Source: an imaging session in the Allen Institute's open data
# A slow seesaw among the inhibitory cells of visual cortex

A mouse runs in front of a striped pattern that does not move. Some twelve seconds pass. Then, with no new event on the screen, dozens of inhibitory neurons near the surface of its visual cortex switch on together, and a handful of deeper ones go quiet. When the stripes rotate, the balance swings back.

This happened repeatedly, though not on every trial, during one hour in one mouse. It could be seen because the animal was at an early stage of training, when each picture stays up for many seconds, and because inhibitory cells of all kinds were recorded together across the upper layers. Most of the deepest cells followed the swing only weakly. They kept reporting which picture was on the screen for as long as it could be measured.

## The cells and the task

Cortical inhibitory neurons inhibit one another as well as excitatory cells. From other work, somatostatin (SST) cells respond well to large patterns and send axons up to layer 1, the outermost layer. VIP cells and SST cells suppress each other and prefer opposite ranges of contrast (Millman et al., 2020, eLife). In auditory cortex, SST cells also hold down the NDNF cells of layer 1, which in turn inhibit the top branches of excitatory neurons (Abs et al., 2018, Neuron).

Here a 16-week-old female mouse carried the calcium sensor jGCaMP8s in inhibitory neurons, without distinction of type. The recording followed 401 cells in a 400 µm square of primary visual cortex, at eight depths from 30 to 306 µm, about 11 times a second. "Activity" means the percentage by which a cell's fluorescence exceeded its baseline. Any cell type named below is an inference.

The mouse watched a stationary grating at 0°, 90°, 180° or 270°. It earned water by licking when the grating turned by a right angle. There were 258 changes, typically 11 s apart, with a range of 7 to 72 s. Twelve came with free water and the rest were tests. Early licks postponed the next change, and on sham trials nothing changed.

For 27 minutes the mouse worked well, answering 82 of 90 test changes and only 4 of 19 shams. After receiving about 0.85 ml of water it largely quit, answering 19 of the remaining 156. It ran for 72% of the hour, latterly in sprints that exceeded 80 cm/s. After it quit, 87% of contacts with the lick sensor came at speeds above 40 cm/s and may not have been licks, so some late answers were probably accidents.

## Two groups pull in opposite directions

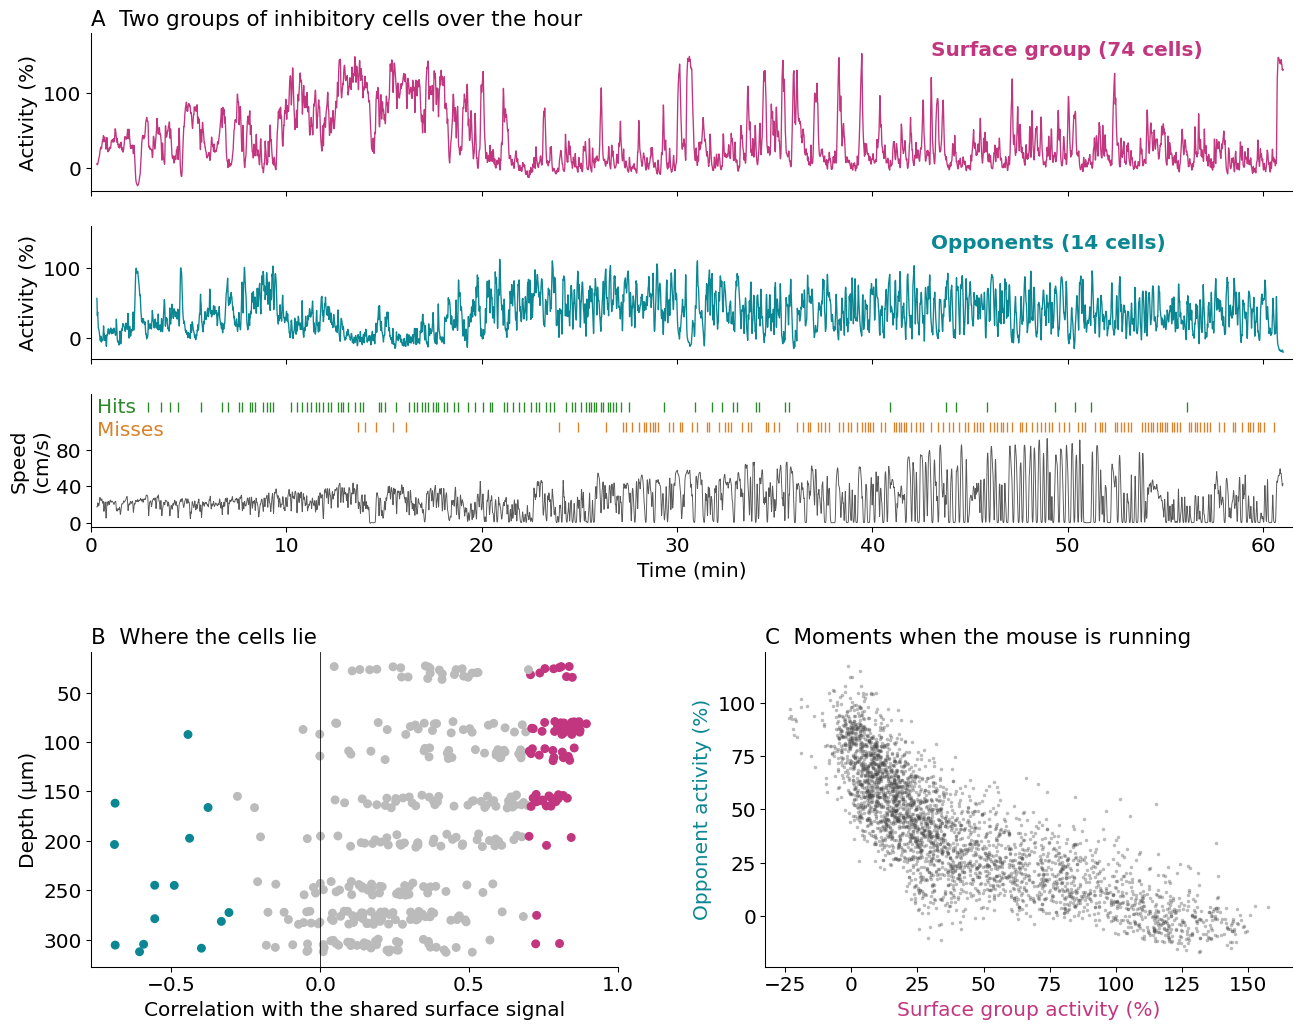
**1. A large group near the surface moves as one, against a few deeper cells.** Seventy-four cells, the surface group, followed one slow signal closely, with correlations above 0.7 after allowing for running and the grating. They made up 31 of the 57 cells at 86 µm, around the lower border of layer 1, but only 3 of the 160 cells at 248 µm or deeper. Distance hardly mattered. Pairs less than 100 µm apart correlated at 0.67, and pairs more than 300 µm apart at 0.65. These cells were picked for their likeness, but among all cells down to 112 µm, near and far pairs were also alike, at 0.34 and 0.33. The typical pair outside the groups reached 0.22. The surface group has no sharp boundary, since another 153 cells followed the same signal more loosely.

Fourteen cells, the opponents, did the reverse. Thirteen of them lay at 160 µm or deeper. During running, when the surface group was low, the opponents averaged 66% activity. When it was high they averaged 7%. The other cells at 200 µm and deeper moved modestly with the surface group, rising from 12% to 22% in the first 18 minutes and from 23% to 35% afterwards.

The opposition was stable. Groups chosen in one part of the session were opposed in the other part, with correlations of −0.69 and −0.79 once running and the grating were allowed for. Traces shifted in time never went beyond −0.30.

Running does not explain it. As is known for several inhibitory types during visual stimulation (Pakan et al., 2016, eLife), running raised activity widely, here in 351 cells, and lowered it in only 7. It raised both groups, although the opponents tracked speed better, with a correlation of about 0.4 over the hour against 0.07 for the surface group. Nor does the opposition look like an optical effect. Opposed cells could be found in the same focal plane, and the background glow around the opponents moved weakly with the surface group, against the opponents themselves. The opposition was present, though weaker, before that glow was subtracted.

The probable mechanism is mutual inhibition. Depth and behaviour suggest that the opponents are SST cells and that the surface group mixes layer 1 cells with VIP cells. In models, strong SST–VIP inhibition turns small differences in input into large swings (Hertäg and Sprekeler, 2019, PLoS Computational Biology). The opponents' changes came a few tenths of a second earlier, but calcium signals of different speeds could produce such a lead. A shared input acting with opposite signs would also fit.

## What tips the balance

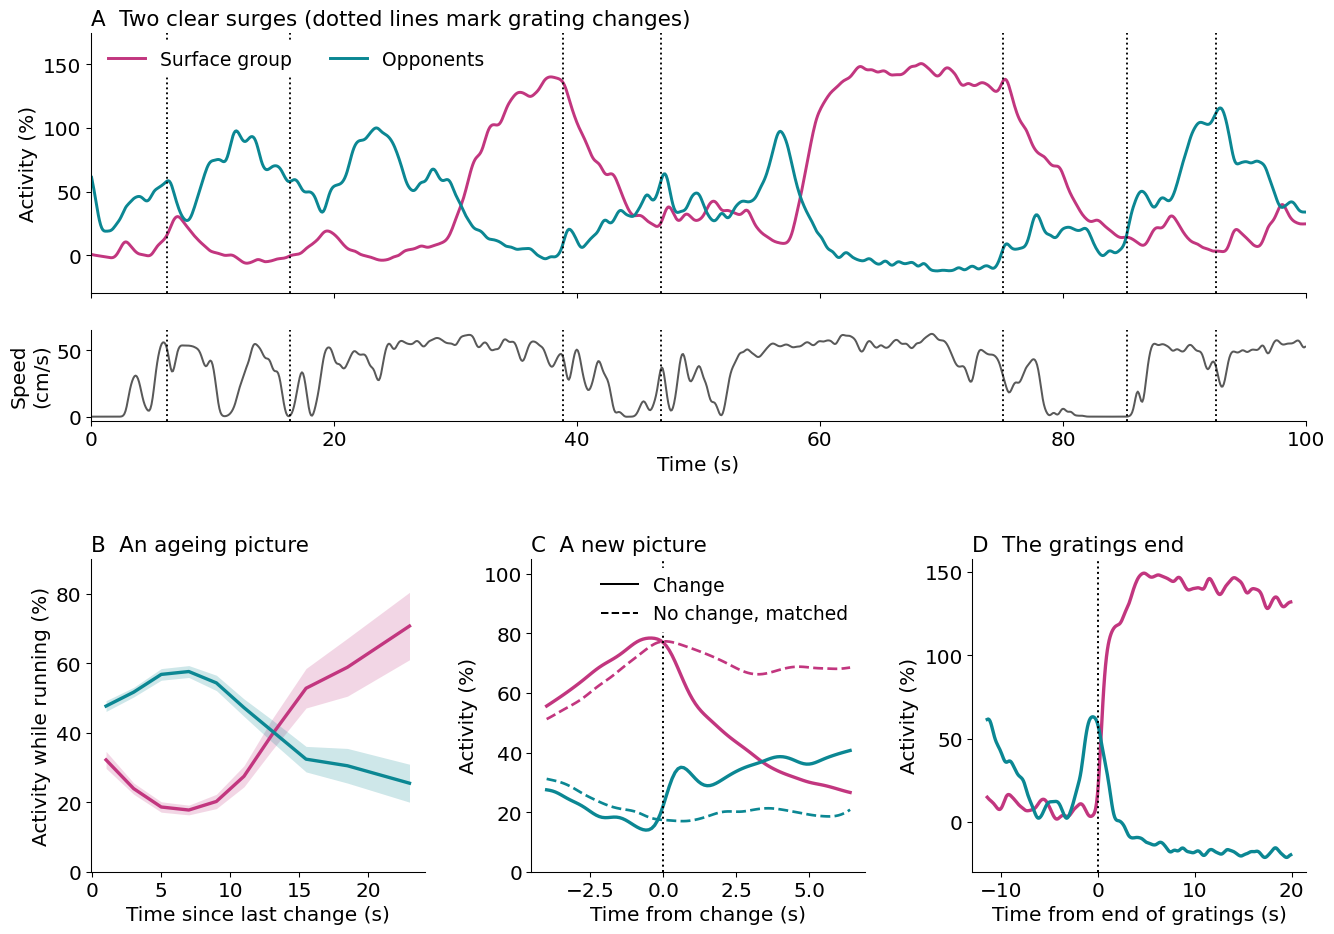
**2. The surface group tends to take over when the picture grows old.** From minute 18 onward, the surface group was mostly low, with occasional surges. It made 34 surges above 60% activity that lasted at least 2 s. The median surge lasted 7 s and the longest 26 s. These were collective events: in a typical one, 89% of the group's cells reached a level that they exceeded for only a quarter of the hour.

Surges seldom began under a fresh grating. The median onset came 12.5 s after the last change. Thirty-two of the 34 began more than 7 s after a change, although such moments made up only 45% of the time. Nearly half of the gratings that lasted beyond 15 s brought a surge.

In the running mouse, the surface group averaged 18% activity between 3 and 9 s after a change, and 65% beyond 15 s. The opponents fell from 59% to 29%. Speed was similar in the two periods, at 47 and 40 cm/s. In the standing mouse the surface group rose much less, from 12% to 26%. Running and an old picture together therefore favoured a full surge.

The mouse itself prolonged the pictures, because every early contact with the lick sensor postponed the change. Old pictures thus tended to coincide with sprints and contacts. With no contact in the previous 5 s, the surface group in the running mouse rose only from 19% to 37%. But behaviour is only part of the explanation. At moments matched for recent running and contacts, the group averaged 23% under a young picture and 61% under an old one.

Recent running and licking predicted 15% of the surface group's variance in held-out stretches. Adding the age of the picture doubled this to 30%. For ordinary deep cells it added almost nothing, from 55% to 57%. Most of the surface group's variation remains unexplained, so it makes a poor clock.

One guess is that running excites both sides, and a fresh grating lets the opponents win. As they tire, the surface cells escape and push them further down. Another is that the surface cells anticipate the next change, as VIP cells ramp up before expected images later in this task (Garrett et al., 2020, eLife). Anticipation of reward seems unlikely, because surges continued long after the mouse had stopped working.

**3. A new picture resets the balance.** After minute 18, 53 changes arrived while the surface group was raised. Within 4 to 6 s it fell from 78% to 30%, and the opponents rose from 15% to 38%. The surges were not simply expiring. At moments with similar activity and running but no change, the surface group slipped only from 74% to 68%, and the opponents stayed at 19%. Reward was unnecessary, since the fall was just as large on the 40 of these trials that the mouse missed.

The opponents are well placed to cause the reset. In the first half second after a change, their activity rose by 18 percentage points, about three times the population average. The surface group's average did not move in that time.

The end of the task supplied the opposite test, once, just as the mouse broke into a run. When the last grating went off, all 74 surface cells rose above their recent running level and all 14 opponents fell below theirs. The surface group reached 143% and stayed high for the remaining 20 s. This fits release from visually driven inhibition. Against it, the surface group averaged only 21% in the 20 s before the very first grating, when the mouse was also running. If the screen looked the same at both times, which is not known, absence of a grating is not sufficient.

**4. For eight minutes the seesaw stuck, and the mouse still performed well.** From minute 10 to minute 18, the surface group stayed above 60% activity for 87% of the time. In the following nine minutes it did so for 14%. During the high spell, changes only dented it: activity dropped from 103% to 79% and was back at 100% within about five seconds. In the ten minutes before the spell, an ageing picture raised the group only from 28% to 44% during running. The rules in findings 2 and 3 thus depend on some slower condition of the animal.

This spell recruited the most unusual cells in the recording. Few cells were sparse, in the sense of having rare, large peaks. Only 16 of the 401 were clearly so, and 14 of those lay within 112 µm of the surface. The four most extreme were all at 30 or 86 µm. They exceeded half their peak level for 1–3% of the task, against 9% for a typical cell. Between 94% and 100% of that strong activity fell inside these eight minutes. Two of them lit up again when the gratings ended, so those two at least had not merely drifted out of focus. They may be cells with high thresholds that join only the strongest or longest surface states.

Detection did not measurably depend on the state. While the mouse was working, it answered 45 of 50 changes that arrived with the surface group high, and 31 of 34 with it low. Reaction times were 0.46 and 0.45 s. The high spell also ended nine minutes before the mouse quit, so it is not a simple marker of engagement.

A sustained neuromodulatory drive, perhaps acetylcholine, could hold the surface cells up against their opponents. That is a guess, and there was no pupil measurement to check arousal. A right-angle turn of a large grating may also be too easy to reveal any cost to vision.

## The picture does not fade

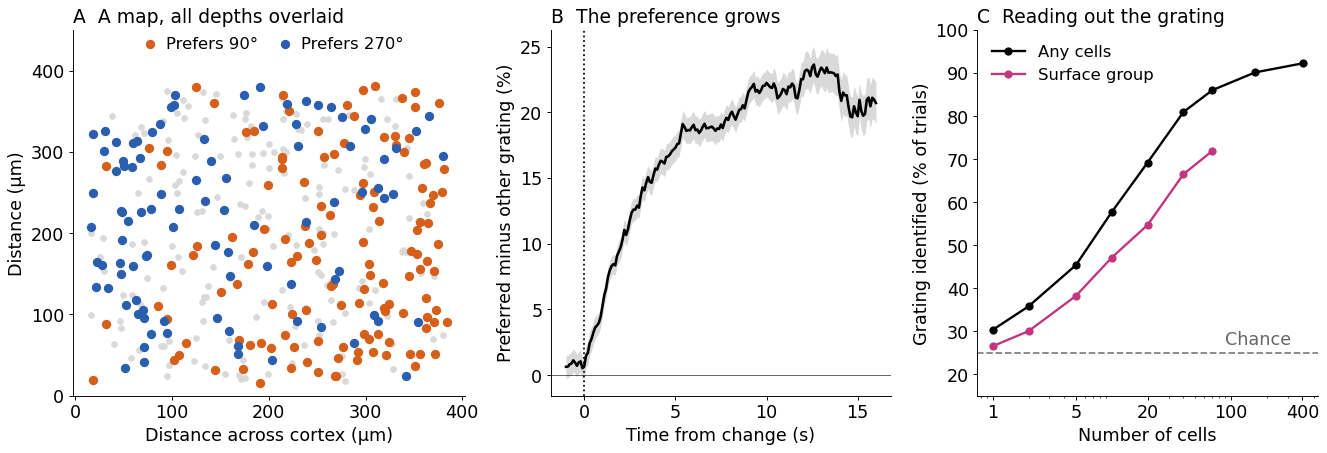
**5. Inhibitory cells form a map of the stationary grating, which builds for a few seconds and then holds.** Between 3 and 6 s after a change, 303 cells (76%) still distinguished among the four gratings, after allowing for running and slow drift. Shuffled trials gave almost none. The fraction was 90% at 200 µm and deeper, and 61% above. It included all 14 opponents and 34 of the 74 surface cells.

Orientation was only part of the signal. The 90° and 270° gratings have the same orientation and should differ only in where their light and dark bars fall. Yet 227 cells (57%) told them apart, and their preferences were laid out across the cortex. In one outer third of the field, 49 of 64 selective cells preferred 270°. In the opposite third, 71 of 92 preferred 90°.

The gradient ran the same way at all eight depths, and before and after the mouse quit. The background glow showed it too, but the differences in cell bodies were about five times larger, so contamination is an unlikely source. The other pair of gratings, 0° and 180°, divided only 91 cells and produced no such gradient.

In fluorescence, the preference grew slowly. The gap between the preferred and the other grating was 2 percentage points in the first half second, 11 at 2 s, 18 at 5 s and 22 at 10 s, where it levelled off. It also grew when the mouse kept running throughout. Slow accumulation of calcium may account for much of the rise, since firing estimated from the same traces showed about two thirds of the full preference within the first half second. It cannot easily explain why the signal never declined much.

The map probably reflects the ordinary map of visual space. Cells a few hundred micrometres apart look at different parts of a broad stripe, and each pools the excitation around it. Small eye movements could keep refreshing that input. The result also limits the explanation of the seesaw. The grating's influence on the circuit as a whole does not die away, so any fatigue is probably particular to the opponents or their inputs.

**6. A few dozen cells are enough to name the picture.** Activity 3 to 6 s after a change identified the grating on 92% of held-out trials, where chance is 25%. Ten randomly chosen cells gave 58%, twenty gave 69% and forty gave 81%. Forty surface cells gave 66%. Running speed alone gave chance performance.

A readout built from those early seconds still named 39 of the 41 gratings that survived to 20 s. That included 14 of 15 viewed while the surface group was high, which argues against surges being moments when the mouse shut its eyes. The same population also carried speed. Forty cells predicted half its variance, and all 401 predicted three quarters. The likely reason so few cells suffice is that the code is dense, with most cells continuously carrying a little of both signals.

## When the mouse stops answering

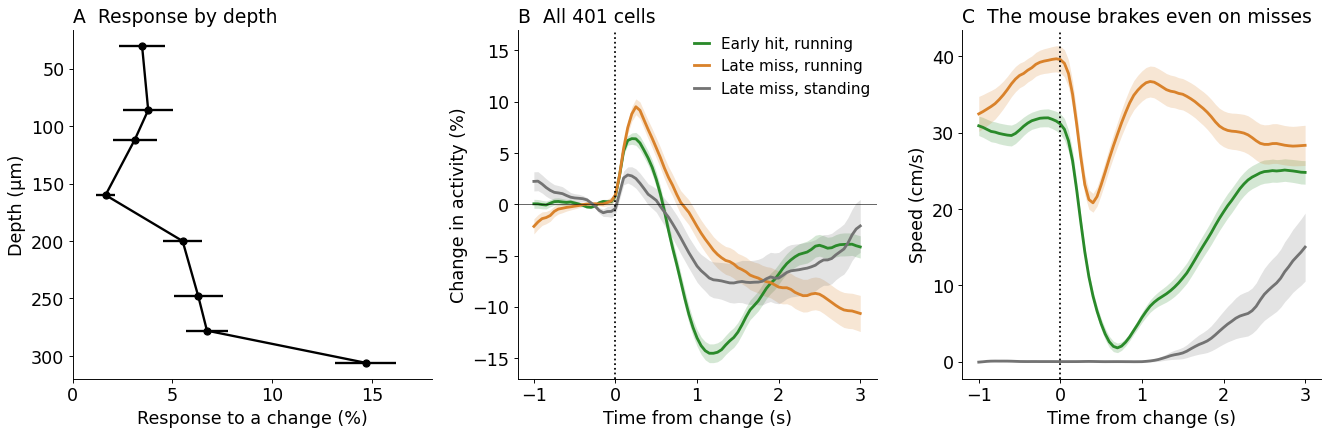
**7. The response to a change depends on depth and running, and survives the loss of interest.** A change excited 249 cells (62%) and suppressed 46. No cell responded reliably to shams. The average response reached half height in about 0.1 s and peaked at 0.25 s, ahead of the typical lick at 0.45 s. At 306 µm, 91% of cells were excited and the mean rise was 15 percentage points. At 160 µm, the least responsive depth, 39% were excited and the mean rise was 2. Shallower cells rose by 3 to 4. The background glow also responded most at 306 µm, but subtracting it in full still left 74% excited there, against 30% at 160 µm. The deepest cells lie nearest layer 4, where input from the thalamus mainly arrives. That may explain their advantage, as may a different mix of cell types.

Quitting did not weaken this response. It averaged 5.3 points on early hits and 5.4 on late misses. Among late misses, however, it was 7.5 points when the mouse was running and 1.8 when it was standing. Activity was already falling in the standing mouse, and allowing for that brings its response to about 3, so running roughly doubled it. With running trials alone, late misses gave somewhat more than early hits, at 7.5 against 5.1, although the mouse also ran faster then.

The animal's legs showed that it still noticed. On missed changes it slowed from 39 to 23 cm/s within about half a second, then sped up again. It lost at least a quarter of its speed on 47 of 61 such trials, against 3 of 12 late shams. The grating could be read from the cells on 94% of late misses. These were most likely failures of motivation, perhaps because the mouse was no longer thirsty.

A dip followed the response, soonest on hits. A second or so after the change, as the mouse stopped to drink, 291 cells (73%) fell below their earlier level. Withdrawal of the running drive probably accounts for part of this, although stops at other times produced a dip only about a third as deep. The rest need not reflect reward. In the running mouse, activity fell by 13 points on hits, but it also fell by 9 points within 2 to 3 s of unrewarded misses. Loss of the old picture's drive probably contributes to both.

## What remains open

This session shows an opposition between two sets of inhibitory cells, its dependence on the age of the picture, and a lasting spatial pattern in the cells around them. It does not show their molecular identities, their connections or their effect on excitatory neurons. The brain moved when the mouse braked, and cell brightness drifted over the hour. Comparisons across seconds are therefore firmer than comparisons between early and late.

If the guessed identities are right, the top branches of excitatory neurons may be inhibited by SST cells while a scene is new and by layer 1 cells once it has grown old. Any VIP cells in a surge would work the other way, relieving those branches by suppressing SST cells. That reading makes a plain prediction. The fourteen opponents should prove to contain somatostatin, and silencing such cells in a running mouse should bring on a surface surge without the twelve-second wait.

